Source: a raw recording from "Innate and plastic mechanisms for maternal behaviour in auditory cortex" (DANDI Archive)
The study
Mouse pups away from the nest emit ultrasonic distress calls. The authors imaged calcium in excitatory or inhibitory neurons of auditory cortex in female mice while playing tones, recorded pup calls and calls morphed in tempo, and asked how much call sensitivity is innate and how experience with pups and oxytocin shape it.

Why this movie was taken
It is one of many recordings, not chosen for what it shows, and may be uneventful. Mouse NV84 (C57BL/6) is a pup-naive virgin female, never co-housed, a control for repeated call exposure under the microscope; this is day 2 of 3. In vivo two-photon imaging, one grey panel: a calcium indicator (type not recorded) in excitatory neurons; cells brighten as calcium rises with firing. The session label suggests calls j1a (non-prototypical), j6b and j5b (prototypical, with the most common inter-syllable interval); sound times are not stored. The clip runs 0 to 58.62 s (230 frames, about 0.26 s apart), from raw frames 702-935 of 1220. A 5-frame running mean (1.3 s) and slight spatial smoothing blur fast events; flickering grain is photon noise. Motion and bleaching are uncorrected; contrast is fixed; scale is not recorded; orientation may be rotated or mirrored.

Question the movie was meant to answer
Do excitatory neurons in a pup-naive female change their calcium signal while prototypical and non-prototypical calls are played, and which cells?

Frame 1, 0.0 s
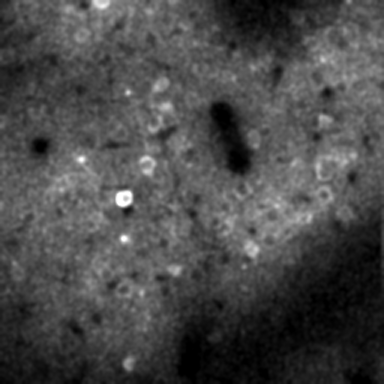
This is a thin optical plane through the auditory cortex of a living, pup-naive female mouse, where excitatory neurons sit in a dense felt of dendrites and axons fed by blood vessels. When a neuron fires, calcium enters through voltage-gated channels, binds the indicator and brightens the cell, then is pumped out over hundreds of milliseconds to seconds, so signal reports recent firing. The experiment asks whether prototypical and non-prototypical pup calls drive these cells before any maternal experience; in other auditory cortex recordings, such sounds typically engage sparse, scattered neurons.

At this moment most somata are dim, many showing as faint rings because the indicator fills cytoplasm but is largely kept out of the nucleus. The neuropil glows diffusely, summing many fine processes. One cell is far brighter than its neighbours, yet still has a darker centre; it may be very active, but a single frame cannot separate that from high expression or chronically raised calcium in an unhealthy cell. Compact bright spots, one trailing a thin process, are probably dendrites or small somata cut by the plane. Unlabelled vessels appear as a dark elongated lumen and small round profiles, while the broad dark zones are probably shadows of overlying surface vessels. No response can be judged yet; this is the baseline.

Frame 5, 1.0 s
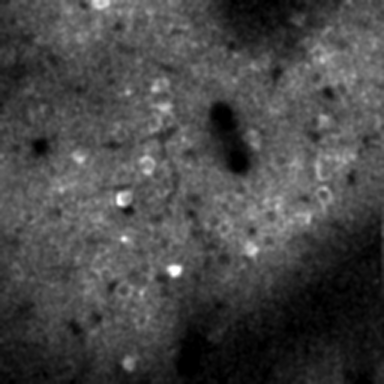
One neuron is probably starting to fire as another's calcium falls. The small compact soma next to the broad vessel shadow brightens steadily through the second, from modest to among the brightest in the plane, while most neighbouring somata and the neuropil barely change. That fits a burst of spikes loading calcium faster than pumps clear it; the running average stretches the apparent onset, so the real rise may be sharper.

The very bright ring-shaped cell loses about 40% of its signal over the same second, mostly on one side, and its nucleus-sized centre becomes less distinct. Decay after earlier firing would do this, which weakens the idea that its brightness was purely fixed expression or chronic overload. The compact spot below it also fades, as if that cell too had fired just before the clip began. The thin process trailing from a nearby bright spot becomes hard to see, so a slight shift of the tissue may contribute, although the long vessel keeps its width. Without sound times, none of this can be called a call response.

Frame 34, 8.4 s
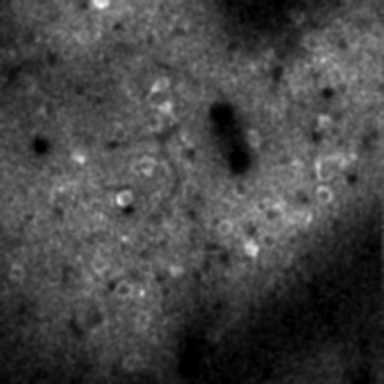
The compact soma beside the broad vessel shadow is firing in separate bursts. Its calcium falls almost to the level of its neighbours by 2.3 s, jumps to the brightest in the plane at 3.6 s, is still high at 4.6 s, then is largely cleared by 5.9 s and stays low. Nearby cells hold steady through these swings, so a depth shift is an unlikely cause, and full recovery argues against chronic overload.

Around 3.6 s a ring-shaped neuron beside the steadily bright soma at the shadow's edge, and another in the far corner of the field, also light up briefly, as do some fine processes. A few scattered cells probably shared a common drive, either a call or a spontaneous network event; without sound times the two look alike.

Meanwhile the formerly brightest ring cell stays at its lower level, and another ring-shaped cell and a round soma dim gradually, consistent with slow calcium clearance, though small focus drift could contribute. Most other neurons show no clear response.

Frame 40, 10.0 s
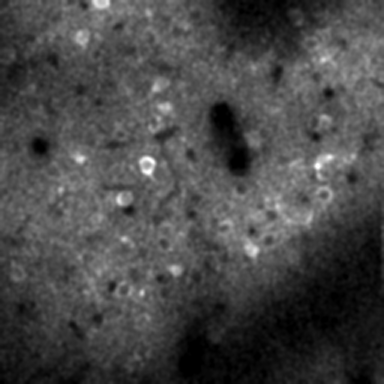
A few scattered neurons begin firing within about a second of one another. The clearest is a ring-shaped cell near the round bright soma that abuts a small vessel: it is faint until 9.0 s, brightens from 9.2 s and is among the brightest in the plane by 10.0 s, at more than three times its earlier signal. Its cytoplasm lights up around a still dark nucleus, as expected for a healthy cell loading calcium during a spike burst. The one-second ramp is about as long as the running average, so the true rise may be much sharper.

A soma in the upper part of the field starts to load at about the same time and has more than doubled its signal by 10.0 s. A curved cell or process near the broad vessel shadow brightens only at 10.0 s, and the compact soma by that shadow rises more gently, so these cells do not switch on together.

The cell outlines and vessels around them stay stable, so local firing explains the rises better than a change of focus. Whether a call drove them remains unknown.

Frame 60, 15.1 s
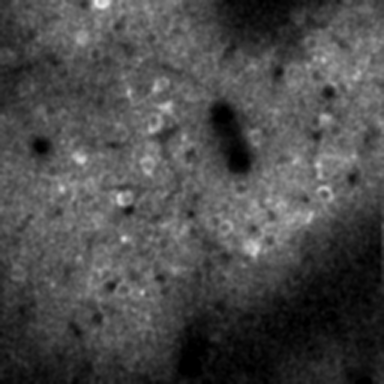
Several neurons finish calcium transients here, one after another, and the upper soma fires twice. The ring-shaped cell near the round vessel-side soma is already past its peak by 10.8 s, and has sunk to a faint ring by about 13 s. The curved cell or process near the broad vessel shadow peaks later, around 11.0 s, as the brightest structure in the plane. It falls sharply by 11.8 s and leaves only a dim, beaded arc by 14.3 s. A pinpoint process farther along that side lights up only from 10.2 to about 11.5 s.

The upper soma peaks at 11.3 s, drops nearly to its resting level by 12.5 s, then reaches a second, equally high peak at 13.8 s. Two spike bursts explain this well, because its neighbours do not change with it. The compact soma by the shadow has a smaller transient that peaks at 11.0-11.3 s and is gone by about 12.5 s.

Decay over a few seconds is what calcium pumping and slow release from the indicator would produce once a burst ends. The staggered peaks fit scattered firing, or different response delays to one call; sound times would be needed to choose. Most other neurons show no clear response.

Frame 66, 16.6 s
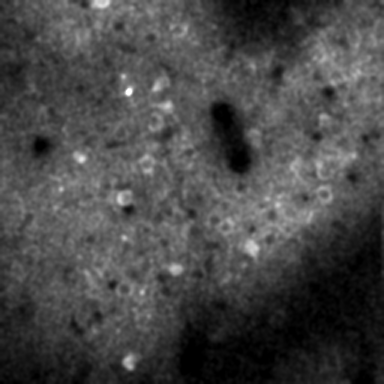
A dendrite or small cell next to the cluster of ring-shaped neurons loads with calcium, and two somata lower in the field follow. The compact spot is dim at 15.1 s, brightens from 15.4 s and is the brightest object in the plane by 15.9 s, staying high to 16.6 s. A fainter spot beside it and the thin process trailing from it brighten too, so these are probably parts of one neuron, perhaps a dendrite crossing the plane and invaded by spikes from its soma. The neighbouring somata hold steady or dim slightly, so this is not a local rise in neuropil.

A soma near the lower edge emerges around 15.9 s. The compact soma by the broad vessel shadow, which had already fired in the first seconds, rises again from 16.1 s. The staggering fits sparse recruitment, by a call or spontaneously. The tissue also slips slightly here, and outlines across the plane change more than at most other moments. A depth shift may therefore help reveal the lower-edge soma, but it explains the intense spot less well.

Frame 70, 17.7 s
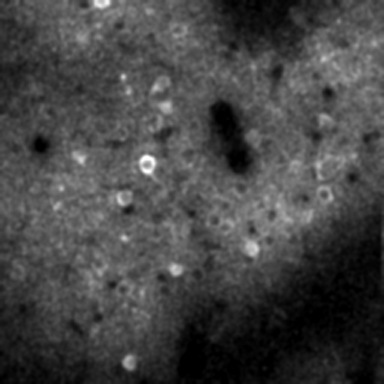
The ring-shaped neuron near the round vessel-side soma, probably the one that fired around 10 s, starts a new calcium transient. It holds as a faint ring until 16.9 s, is slightly brighter at 17.2 s, then climbs steeply to become the brightest cell in the plane by 17.7 s. Its nucleus stays darker than its cytoplasm, and a thin process on its lower side lights up with it, as expected if spikes open calcium channels in the soma and a proximal neurite, probably a dendrite. Neighbouring somata hold steady, so focus drift is an unlikely cause. Two transients in one cell, about 8 s apart, could be repeated call responses or spontaneous bursts.

The compact spot by the ring cluster meanwhile loses calcium steadily and is dim by 17.7 s. Its fainter partner stays about as bright, which weakens my earlier suggestion that both belong to one neuron. The two lower somata remain visible, the lowest dimming slightly.

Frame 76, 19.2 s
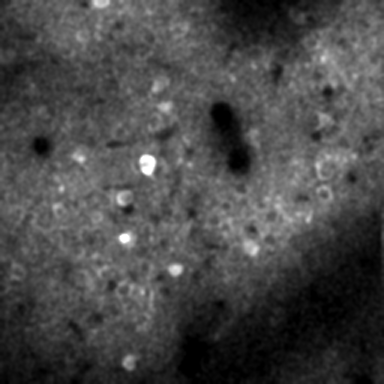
The ring-shaped neuron's transient peaks and holds, and a second cell begins firing about a second later. The ring cell's cytoplasm brightens further until its dark nucleus is almost filled in by 18.4 s, which did not happen around 10 s, so this calcium load is probably larger. The filling may be light from cytoplasm above and below the nucleus, or some indicator inside it; display clipping hides the true peak. The darker centre just begins to return at 19.2 s. Its thin process fades sooner, from about 18.4 s, perhaps because a fine neurite clears calcium faster, though a depth shift could also do this.

Below the vessel-side soma, a compact spot stays dim until 18.4 s, then rises steeply and is intensely bright by 18.9 s, with a faint halo. It is probably a small soma cap or dendrite. The vessel-side soma between the two active structures stays steady, so the drive looks cell-specific. The lag fits scattered firing or different call latencies.

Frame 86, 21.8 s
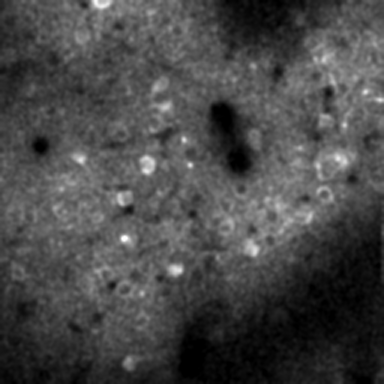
Both firing neurons are now clearing calcium, while other structures switch on briefly. The ring-shaped cell is still bright at 20.0 s, then decays until its darker centre is plain again at 21.0 s and it is only moderately bright by 21.8 s. This full turnover supports a healthy cell ending a spike burst. The compact spot below the vessel-side soma peaks later, around 19.7-20.0 s, and has lost about half its signal by 21.8 s, though an intense core remains.

Two small spots between the ring cell and the long vessel are dim at 20.0 s, brighten together by 20.5-21.2 s and are fading together by 21.8 s, while a faint thread curves away below them. They are probably dendrites or axons, perhaps of one neuron, sharing a spike burst. The compact soma by the broad vessel shadow unloads to a low point near 20.5 s and then fires again, rising steadily to 21.8 s, while its neighbours do not follow.

At 21.8 s, thin processes at the far edge and a spot on the large ring cell brighten, perhaps as new activity. A call link remains unproven.

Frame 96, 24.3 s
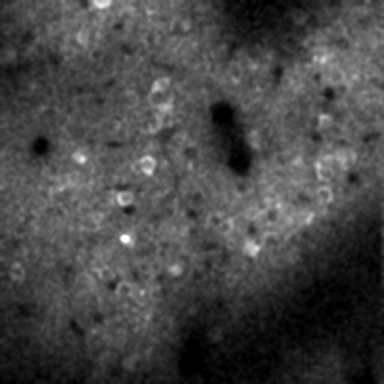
The brief activity at the far edge ends quickly, while the compact structure below the vessel-side soma takes on more calcium before its earlier load has cleared. The far-edge processes and the spot beside the large ring cell are still bright at 22.3 s, but have largely faded by 23.0-23.3 s, while that cell's own ring persists. The spot is therefore probably a separate dendrite or small cell, not a change across the whole soma. Short transients in fine processes fit their high surface-to-volume ratio, which lets pumps clear calcium fast.

The compact structure reaches a low point at 22.0 s, climbs by about 40% to a second, smaller peak at 23.0 s, and then declines only slightly by 24.3 s. Renewed firing is the simplest explanation, since the vessel-side soma beside it stays level and the long vessel keeps its width.

The compact soma by the broad vessel shadow peaks at about 22.0 s and then decays steadily, as it did after its earlier bursts, and the soma near the lower edge continues a slow decline. Both fit calcium clearance. The ring-shaped neuron continues to decay, its nucleus again dark. No new strong somatic response appears.

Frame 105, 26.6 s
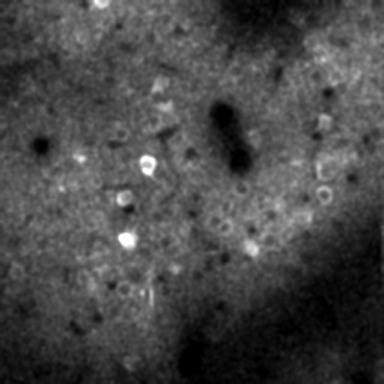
The ring-shaped neuron and the compact structure below the vessel-side soma start new calcium transients almost together. Both dim slightly until 25.1 s, then climb from 25.6 s to become the brightest cells in the plane by 26.6 s, with the steady soma between them little changed. The ring cell's lower neurite lights up again, as expected if spikes invade it.

The ring cell has now risen at about 9.2, 17.2 and 25.4 s, roughly every 8 s. That regularity makes a repeated sound more plausible, though three events could still be rhythmic by chance. The compact structure lagged by about a second last time but not now, so its timing is less fixed. Its small core is joined by a broader glow of soma size, as it was near 20 s, making a neuron's soma likelier than a dendrite alone; display clipping exaggerates the width.

A thin straight process low in the field brightens from 25.6 s, as it did more weakly when the compact structure fired near 19 s. It is probably an active dendrite or axon, perhaps of that neuron or of one with shared input.

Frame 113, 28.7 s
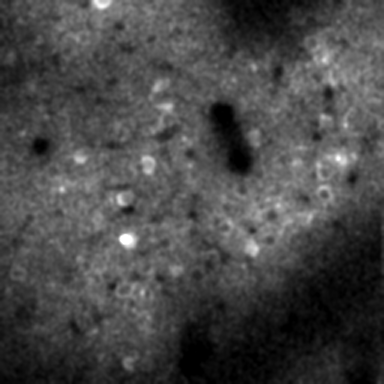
The ring-shaped neuron ends its spike burst and clears calcium, while the compact soma below the vessel-side cell stays heavily loaded. The ring cell dims steadily from 26.9 s and is only moderately bright by 28.7 s, its lower neurite fading with it. The compact soma loses only about a tenth of its signal, so it is probably still firing or clearing calcium more slowly. The steady cell between them argues against a focus change as the cause.

Low in the field, a tiny spot appears at 26.9 s, is sharp by 27.4 s and is nearly gone by 28.4 s. Its abrupt start and end, once the running average is allowed for, mean a true event of about half a second or less. A brief calcium spike in a fine process could do this; a momentary jolt is possible, but surrounding outlines do not change with it. The straight process fades sooner than the compact soma, as a thin neurite that clears calcium quickly would.

By 28.4 s the spot beside the large ring cell brightens again, as around 22 s, together with a thin process near it. Their repeated pairing favours activity in one neuron or in cells with shared input.

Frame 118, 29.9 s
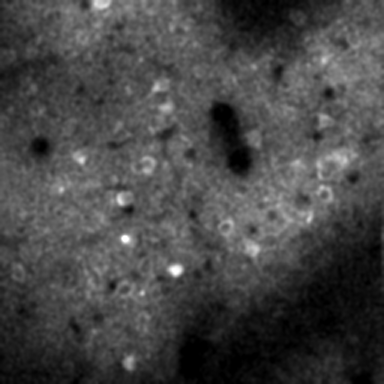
A compact soma on the near side of the broad vessel shadow, low in the field, starts firing as the previously active cells unload calcium. It is dim until 28.9 s, rises from 29.2 s, and is the brightest cell in the plane by 29.9 s. It is probably the same cell that fired in bursts during the first seconds; its return from a dim state fits a healthy neuron with intermittent spike bursts.

The soma near the lower edge loads in parallel, roughly doubling its signal between 28.4 and 29.9 s, as it did alongside the shadow-side soma near 16 s. Shared input is possible, but two coincidences are weak evidence.

The soma below the vessel-side cell now clearly clears calcium: its saturated core shrinks steadily and its halo fades. The ring-shaped neuron keeps dimming, its nucleus plainly dark again. The spot by the large ring cell peaks near 29 s and is fading.

A small ring cell near the bright soma at the shadow's edge looks only slightly sharper, too little to call firing. Whether a call drove the new bursts is unknown.

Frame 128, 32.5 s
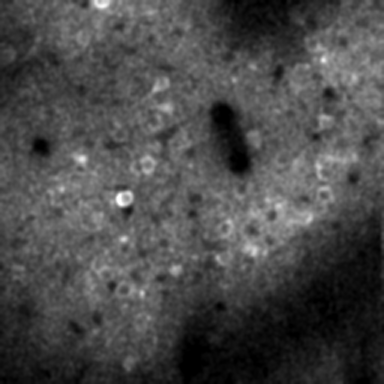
The vessel-side soma, which stayed steady through its neighbours' earlier bursts, now starts firing. It holds at its usual level until 32.0 s, then brightens sharply by 32.5 s into a full ring of cytoplasm around a darker nucleus. Its near neighbours do not brighten with it, so calcium entry during a spike burst is likelier than a focus shift. It is the cell that was brightest when the clip began and decayed within about 2 s, so this is probably its second burst, after some 30 s at rest.

The compact soma by the broad vessel shadow ends its burst: it is still intense at 30.5 s, falls steeply by 31.2 s and fades more slowly afterwards, as calcium clearance would produce. The soma near the lower edge falls with it. The soma below the vessel-side cell also unloads, more gradually, to a small dim spot.

The ring-shaped neuron shows one small rise, about 40% at 31.2 s, and is back at a faint ring by 32.5 s. That is far weaker than its earlier transients, perhaps a few spikes; its roughly 8 s spacing would predict a large one near 33.4 s, a useful test. At the shadow's edge a small cell starts to brighten at 32.3-32.5 s.

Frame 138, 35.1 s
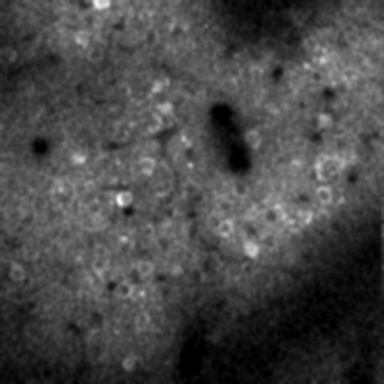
Several neurons here fire one after another, while the ring-shaped neuron fails its test. The vessel-side soma's calcium peaks around 33.0-33.3 s, then falls steadily to a moderate level by 35.1 s, its darker interior returning, as a spike burst ends and calcium is cleared. The small cell at the shadow's edge also peaks at 33.3 s and is back near its resting level by 34.3 s, the quickest decay of the group, which fits a short burst. The soma near the lower edge has a weaker transient at 33.0-33.8 s.

The small ring cell near the steadily bright soma follows: it is faint at 33.3 s, clearly brighter from 33.8 to 34.6 s, then dims. Its dark nucleus and quick decline fit a brief burst. The steadily bright soma beside both cells changes little, so neither event needs a focus shift.

The ring-shaped neuron shows no rise near 33.4 s, which weakens the roughly 8 s rhythm as evidence for a repeated sound, although cortical responses can fail on single trials. Four cells starting within about 1.5 s could share a drive, from a call or from spontaneous network activity.

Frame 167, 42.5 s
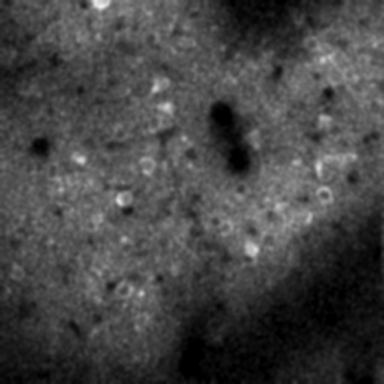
Two small structures between the ring-shaped neuron and the long vessel, the pair that lit up together near 20 s, load with calcium again in two episodes. Both start to rise at 35.1-35.3 s and peak at 36.1 s, the lower one by about two-thirds as much as the upper. Both are dim by 37.6 s, then intense together at 38.9 s and largely cleared by 41.2 s. A faint oblique thread below them appears at the later peak, as before. Repeated co-activation with shared onsets favours dendrites or axon segments of one neuron, with the uneven first event perhaps a weaker or more local signal; separate processes with shared input remain possible. Nearby somata hold steady, so focus drift is an unlikely cause.

A separate pinpoint structure in the ring cluster flashes from about 36.1 to 37.4 s, just after the first episode, and the upper soma brightens weakly at 39.4 s.

The ring-shaped neuron stays a faint ring, with no rise near 41.5 s, so its earlier 8 s spacing now looks less like a repeated sound response. The vessel-side soma settles to its usual level. The soma near the lower edge fades smoothly over several seconds, as calcium clearance after its last burst would produce.

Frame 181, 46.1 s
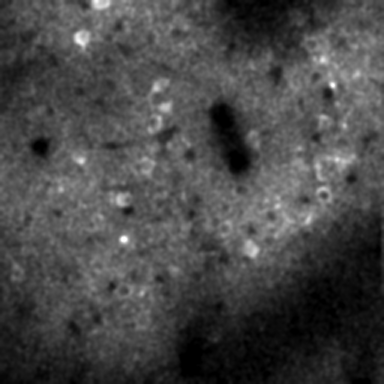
A soma in the upper part of the field starts a strong calcium transient, while the compact structure below the vessel-side soma begins to load again a little later. The upper soma, which fired twice around 11-14 s, is indistinguishable from the neuropil until 44.8 s, is plainly bright by 45.6 s and among the brightest cells by 46.1 s, with a short stub that is probably a proximal dendrite. The bright cell near it barely changes, so a spike burst is likelier than a focus shift. The compact structure stays low until 45.3 s and then doubles its signal to an intense point by 46.1 s. The ring-shaped neuron is still faint.

A tiny spot beside a small vessel and the patch next to the large ring cell begin to brighten at about 46 s, perhaps as active dendrites and a soma just out of the plane. The vessel-side soma dims by about a sixth over the last second, so a slight shift of the tissue may accompany these events, but it would not brighten several distant cells at once. Their shared timing late in the interval could reflect a call or spontaneous activity.

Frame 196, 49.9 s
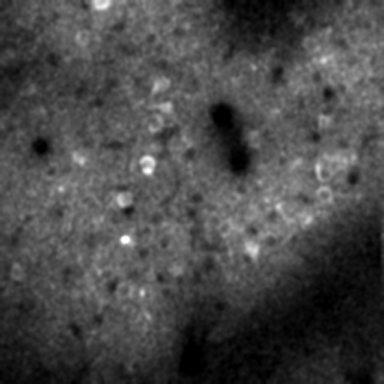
The ring-shaped neuron fires strongly again after about 20 s with at most one small rise, as the upper soma finishes its burst. The ring cell is faint at 46.1 s, bright by 46.6 s and brighter at 47.4 s. It loses more than half of that gain by 47.9-48.1 s, rebounds to a higher peak at 49.2 s and is dimming by 49.9 s, its dark nucleus and lower neurite still visible. That fits two closely spaced bursts. The vessel-side soma dims slightly at 46.3-47.4 s and is back to normal by 47.9 s, so the tissue did shift briefly during the first burst, but the rebound came after it had returned. The compact structure follows the first rise and fall but only partly the second. This onset is off the earlier 8 s spacing, weakening that rhythm further. The upper soma has largely cleared its calcium by 48.1 s, leaving a faint ring.

At the far edge, beaded processes peak at 46.3-47.1 s and vanish by 48.1 s. A diffuse patch beside the large ring cell peaks around 47.1-47.4 s and decays more slowly, while that cell's own ring persists. They lit together near 22 and 29 s too, so they may be one neuron's dendrites and an out-of-focus soma.

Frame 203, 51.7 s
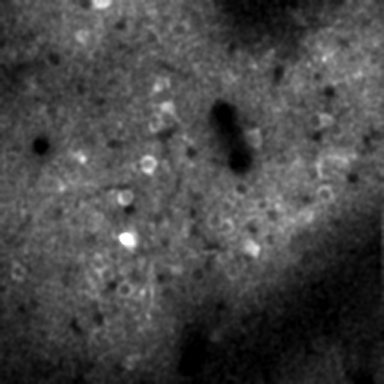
The compact structure below the vessel-side soma takes on a new calcium load as the ring-shaped neuron clears its own. The structure holds as a small intense core until 50.7 s, then spreads to soma size from 51.2 to 51.7 s with a bright flank. The ring-shaped neuron fades steadily, most clearly at its lower pole, until a thin, even ring surrounds a dark nucleus, as expected after a spike burst. The vessel-side soma barely changes.

The small cell at the shadow's edge, last clearly active near 33 s, has a modest transient that peaks at 50.7-50.9 s and is fading by 51.7 s.

The tissue slips sideways around 50-52 s, so a small change of depth may add to the compact structure's widening. Even so, its near doubling of signal while the vessel-side soma and the steadily bright soma hold their levels is best explained by firing. The thin straight process brightens modestly as the widening begins, as it did near 19 and 26 s, which fits a fine neurite of this neuron, or of a partner with shared input. Whether a call was involved cannot be told.

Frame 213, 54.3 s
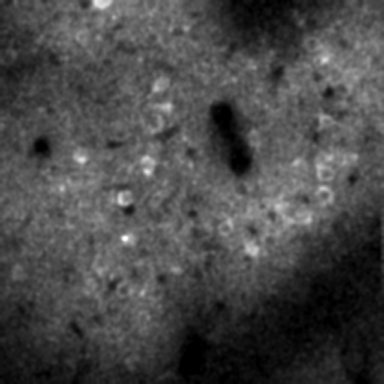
The compact structure below the vessel-side soma loses most of its signal, probably by clearing calcium after its last burst. It shrinks steadily from soma size at 51.7 s to a small intense core by 53.5 s, and is weaker still at 54.3 s, with less than half its peak signal, while the vessel-side soma barely changes. The loss takes about two seconds, similar to its decline after the burst near 20 s. The ring-shaped neuron also keeps dimming: its even ring breaks up from about 53.0 s, leaving the lower pole brightest, with no new burst.

The small cell at the shadow's edge and the upper soma also return to rest, so this is a quiet stretch in which recently active cells unload and none begins a strong transient.

The tissue is still slipping slightly sideways, so the exact decay rate of a structure this small should be read with care. A large depth shift is unlikely, because the unchanging somata beside it hold their brightness.

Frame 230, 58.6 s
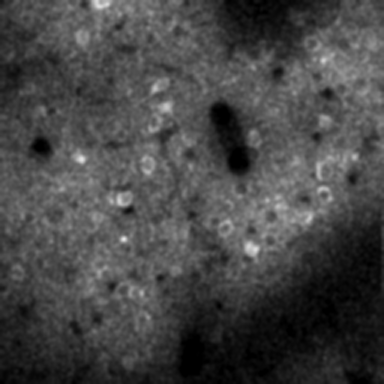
The paired small structures between the ring-shaped neuron and the long vessel load with calcium again, this time with the clearest view of their neurite. They are dim at 55.0 s, intense together at 55.8-56.3 s, weaker by 57.1 s and nearly gone by 57.9 s. A fine thread lights up with them, running from the lower structure down past the level of the compact structure, with a short bright segment further along its path. The shared onset and near-continuous path strengthen the case for one neuron's dendrite or axon weaving through the plane. The thread is nearly lost by 57.1 s while both spots persist, perhaps through faster clearance in a thinner process or simply its weaker signal.

The compact spot by the ring cluster, which was intense near 16 s, brightens more weakly at about 55-56 s, slightly before the pair peaks, and the compact structure rises slightly and then dwindles. The upper soma begins a small rise from 57.3 s. Most nearby somata change little. Overall, this clip shows sparse, irregular activity; without sound times, call responses in this pup-naive female cannot be established.

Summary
In the auditory cortex of this pup-naive female, a few excitatory neurons load calcium when they fire and then clear it over seconds, while most somata and the neuropil change little. The vessel-side soma is brightest at 0 s, decays within about 2 s, and fires once more at 32.5-33.3 s. The compact soma by the broad vessel shadow fires strongly at about 1, 3.6 and 30 s and more weakly near 11, 16-19 and 22 s. The ring-shaped neuron rises near 9, 17 and 25.5 s, shows only one small rise (31 s) in the next 20 s, then fires twice between 46 and 50 s. The compact structure just below the vessel-side soma is loaded around 19-29 s, with peaks near 20, 23 and 27 s, and again from 46 to 53 s. The upper soma fires near 11, 14 and 46 s. Two small structures near the long vessel light together at about 21, 36, 39 and 56 s. The plane stays largely stable; brief tissue shifts, clearest near 16, 46-47 and 50-55 s, make only the weaker events there doubtful.

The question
The movie answers the question only partly. Scattered excitatory neurons clearly change their calcium signal. The best case is the ring-shaped neuron, faint at 16.6 s, intense at 26.6 s and faint again at 42.5 s while neighbours hold steady. The compact structure (26.6 s), the shadow-side soma (3.6 and 29.9 s), the vessel-side soma (32.5-33.3 s) and the upper soma (46.1 s) also brighten. Such sparse activity resembles awake rat auditory cortex, where sounds drive high firing in under 5% of neurons at any instant (PMC2214813), but spontaneous activity may look similar. The movie does not show that calls caused any of this, or whether prototypical calls differ from non-prototypical ones, because no sound times are stored. In two other recordings from this mouse, also on day 2, the same cells are recognisable and several fire again. The ring-shaped neuron has one large transient in the prototypical-call clip and many in the tempo-morphed clip, but those clips are untimed too. None of this can show an effect of repeated exposure.

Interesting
1. The ring-shaped neuron fires at intervals of about 8 s, three times, then stops and resumes off that rhythm. Across cells, onsets also bunch, for example near 3, 10, 16, 21, 33 and 46 s, but that bunching is not robustly above chance. This could mean a sound response that adapts or ends when the sound changes, or chance bursting. Confidence in a sound link is low. Aligning the full recording to sound times and comparing it with silent periods would test it.

2. The paired structures and an oblique thread brighten together repeatedly, most clearly at 55.8-56.3 s; near 36 s the lower one rises about two-thirds as much as the upper. They are probably one neuron's dendrite or axon, with the uneven event perhaps a local signal; I am moderately confident. A z-stack with sparse labelling and fast multiplane imaging would show continuity and spread.

3. The ring-shaped neuron rises about a second before the compact structure near 18 s, together with it near 25.6 s, and slightly after it near 46 s, while the soma between them never brightens with them. Each also fires without an equally strong response from the other. They may share input at times, or coincide by chance; confidence is low. A thin straight process tends to brighten with the compact structure and may be its neurite. Motion-corrected correlations against shuffled data, then paired recordings or single-cell photostimulation, would test this.

